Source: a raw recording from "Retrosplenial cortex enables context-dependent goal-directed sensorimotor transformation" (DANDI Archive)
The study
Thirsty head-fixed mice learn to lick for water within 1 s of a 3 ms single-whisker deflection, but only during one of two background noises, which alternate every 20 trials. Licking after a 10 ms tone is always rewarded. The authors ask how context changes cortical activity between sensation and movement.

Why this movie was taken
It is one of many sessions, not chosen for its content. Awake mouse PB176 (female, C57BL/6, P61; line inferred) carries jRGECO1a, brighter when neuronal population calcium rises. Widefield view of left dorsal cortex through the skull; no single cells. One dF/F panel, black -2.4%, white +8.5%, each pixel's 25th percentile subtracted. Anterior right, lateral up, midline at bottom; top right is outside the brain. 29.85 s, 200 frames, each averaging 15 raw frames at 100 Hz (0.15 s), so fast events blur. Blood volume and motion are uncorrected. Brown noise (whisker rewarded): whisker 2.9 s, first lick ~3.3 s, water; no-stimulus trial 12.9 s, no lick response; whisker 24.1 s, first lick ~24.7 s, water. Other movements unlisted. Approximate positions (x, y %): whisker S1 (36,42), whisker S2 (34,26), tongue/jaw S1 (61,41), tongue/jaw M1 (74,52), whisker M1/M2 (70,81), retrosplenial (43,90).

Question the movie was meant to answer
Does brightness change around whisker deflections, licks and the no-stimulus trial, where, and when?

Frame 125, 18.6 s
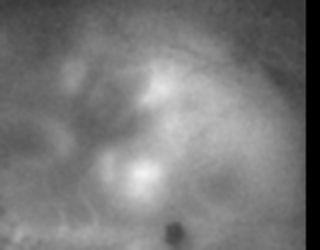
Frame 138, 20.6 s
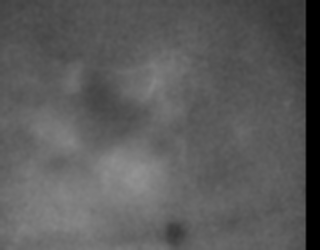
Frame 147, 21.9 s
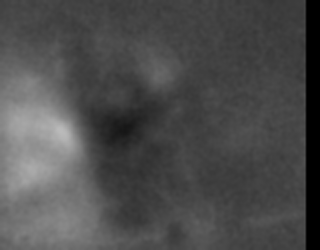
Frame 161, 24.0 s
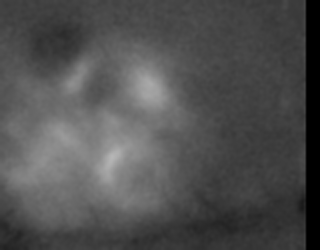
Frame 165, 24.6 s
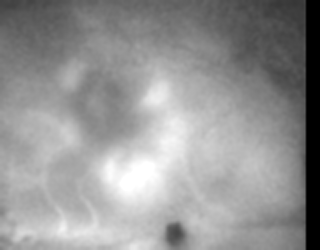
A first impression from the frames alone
A relative low near whisker motor cortex accompanies the whisker S1 low. Inside the bright frontal fan at 18.6-18.75, 24.6 and 25.5 s, a rounded patch near the whisker M1/M2 position stays darker than its surroundings while whisker S1 is also a relative low. Separate lows near whisker motor cortex also appear with low whisker S1 at 10.5 s and about 22.9 s, and both sites rose together after touch at 3.0 s. Whisker S1 and M1 are known to be reciprocally connected. By inference, the whisker network may be left out of, or suppressed during, body-movement states as a linked unit, rather than whisker S1 alone being inhibited. The notes describe the S1 low but not this frontal partner during movement.

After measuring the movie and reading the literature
Whisker motor spot lags with whisker sensory cortex
In 20 of 23 bright episodes in three mice, when most of the cortex lit up, a small frontal spot and the whisker-touch area both brightened less than their surroundings; whether the two are held back together as a unit is untested.

When this mouse licks or makes an unlisted movement, nearly all imaged cortex brightens. Inside the frontal fan a round patch near (70%, 74%) stays about 0.7-1.1% dF/F below its ring, while whisker S1 is 1.0-1.8% below its own. Counted with fixed, unfiltered sites, both are low in 20 of 23 bright episodes from five calcium movies of three mice, 3 of 3 in this one. The patch still gains 2.8-4.8%, so it is recruited less, not suppressed. At touch its patch/ring ratio is 1.05, against 0.77-0.80 in the episodes, so a fixed dim spot is unlikely.

The tests that would settle meaning could not be run: there is no whisker or body video, raw fluorescence or blood correction.

Evidence on linkage is mixed. With touch frames and global signal removed, wS1 and the patch covary clearly in three of five movies (r 0.38, 0.65, 0.39), weakly in one (0.18) and not in PB174 (-0.25). Removing three or six components of other cortex leaves a compact frontal partner of wS1 in five of five calcium movies and not in the one tdTomato movie. Removing only one component does so in two of five, and tdTomato then gives 0.58 at the patch. Within bright frames, tdTomato coupling (0.34) is close to calcium (0.38-0.60), and the control shows small lows of the same sign in 2 of 3 episodes. The separation from the control comes from quiet frames, and from the size and shape of the low. In the second PB176 movie other frontal points correlate too. So the joint low in movement is seen, a shared ongoing signal is likely in two mice, and "a unit left out of movement" is inference.

Two details of the first reading need correction. The touch-evoked frontal peak lies about 0.75 mm anterior of the low; they may be wM2 and wM1 (inference). At 10.5 s the posterior cortex darkens broadly with S1 clipped, and at 22.9 s the frontal low is weak and displaced.

The source paper plots quiet-window seed correlations for wS1 and wM1/2; I found no mention of the movement low in the passages read. The nearest result is PMC5196025: wM1 receives wS1 input, falls silent when wS1 is inactivated, and its layer 2/3 cells lose firing during whisking. Whisking in these bouts could therefore produce the frontal low. What remains new is the mesoscale pattern in single episodes.

Percentile subtraction cannot create covariation; 0.15 s averaging hides order, and skull scatter and strongly rising neighbours could shape part of the hole.

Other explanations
1. The hole is only what remains between three strongly rising neighbours (tongue/jaw, anterior motor, medial M2): about 25%. For: absolute rise; filter side-lobes; PB174; bright-frame coupling no better than control. Against: disc-ring low without filter, quiet-frame covariation in 3 of 5 movies.
2. Whisking itself: layer 2/3 of wM1 loses firing at whisking onset (PMC5196025), so the low could mark whisking. Untested without video; about 30% as cause of the frontal part, overlapping the best explanation.
3. Fixed vessel, bone or expression feature: about 7%. For: no raw image; a vessel passes close. Against: ratio 1.05 at touch, 0.8 in episodes, three mice.
4. Uncorrected blood or motion: about 7%. For: tdTomato also shows same-sign small lows and similar bright-frame correlation. Against: about one fifth to one quarter of the size in PB176, no rounded spot, onset within 0.15-0.3 s.
5. Touch-evoked frontal area and the low are one spot: not supported, peaks about 0.75 mm apart. wM2 and wM1 is an inference.

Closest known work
Nearest: PMC5196025 (opened, passages), Sreenivasan 2016. wM1 is defined by wS1 axons; its layer 2/3 firing falls at whisking onset and stays low; inactivating wS1 hyperpolarises wM1. Same: linked wS1-wM1 decrease. Left as new: only the mesoscale picture, a frontal spot under-recruited with S1 in single unaveraged bright episodes.
PMC13313688 (opened, passages; source): quiet-window seed maps, not movement.
PMC8285666 (opened, passages), Esmaeili 2021: widefield; in hit trials wM1, wM2, tongue/jaw and limb areas rise in the delay; deactivation is orofacial after touch. Differs: no wM1 hole in the passages read, and wM1 is listed among rising areas, which agrees with the absolute rise here.
PMC5798595 (opened, passages): stimulation map of wM1/wM2; notes debate whether the region drives or suppresses whisking.
PMC3556600 (listed only, a check, not opened): rat whisker motor cortex split into sensory-input and motor-output areas; a lead for the 0.75 mm offset.

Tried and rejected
Raw-pixel correlation after global-mean removal: -0.10 at the patch in main, only a less negative island. Uncorrected local-contrast correlation rejected as evidence: tdTomato 0.85 against 0.54-0.63 in calcium movies. Bright-frame coupling rejected as evidence: tdTomato 0.34 against 0.38-0.60. Static gain rejected by the patch/ring ratio. Touch map overlay: adjacent, not coincident. Earliest touch response at the patch clear only in the second PB176 movie at 14.5 s (+0.34, +0.54; sd 0.12), so no wM1-before-wM2 sequence is claimed.
PROCESSING: subtracting each pixel's 25th percentile is a constant offset and cannot create covariation, though it sets the zero of dF/F. The 0.15 s averaging hides order within an event. Saturation is 0.05% of pixels in main, no duplicate frames; clipping does affect S1 at 10.5 s. Light scatter through the skull can raise the patch and blur its edge. My centre-surround filter can exaggerate a hole, so unfiltered disc-ring values are given. The excerpts are 30 s each. Searches found no earlier report of this movement low; the last was refused.

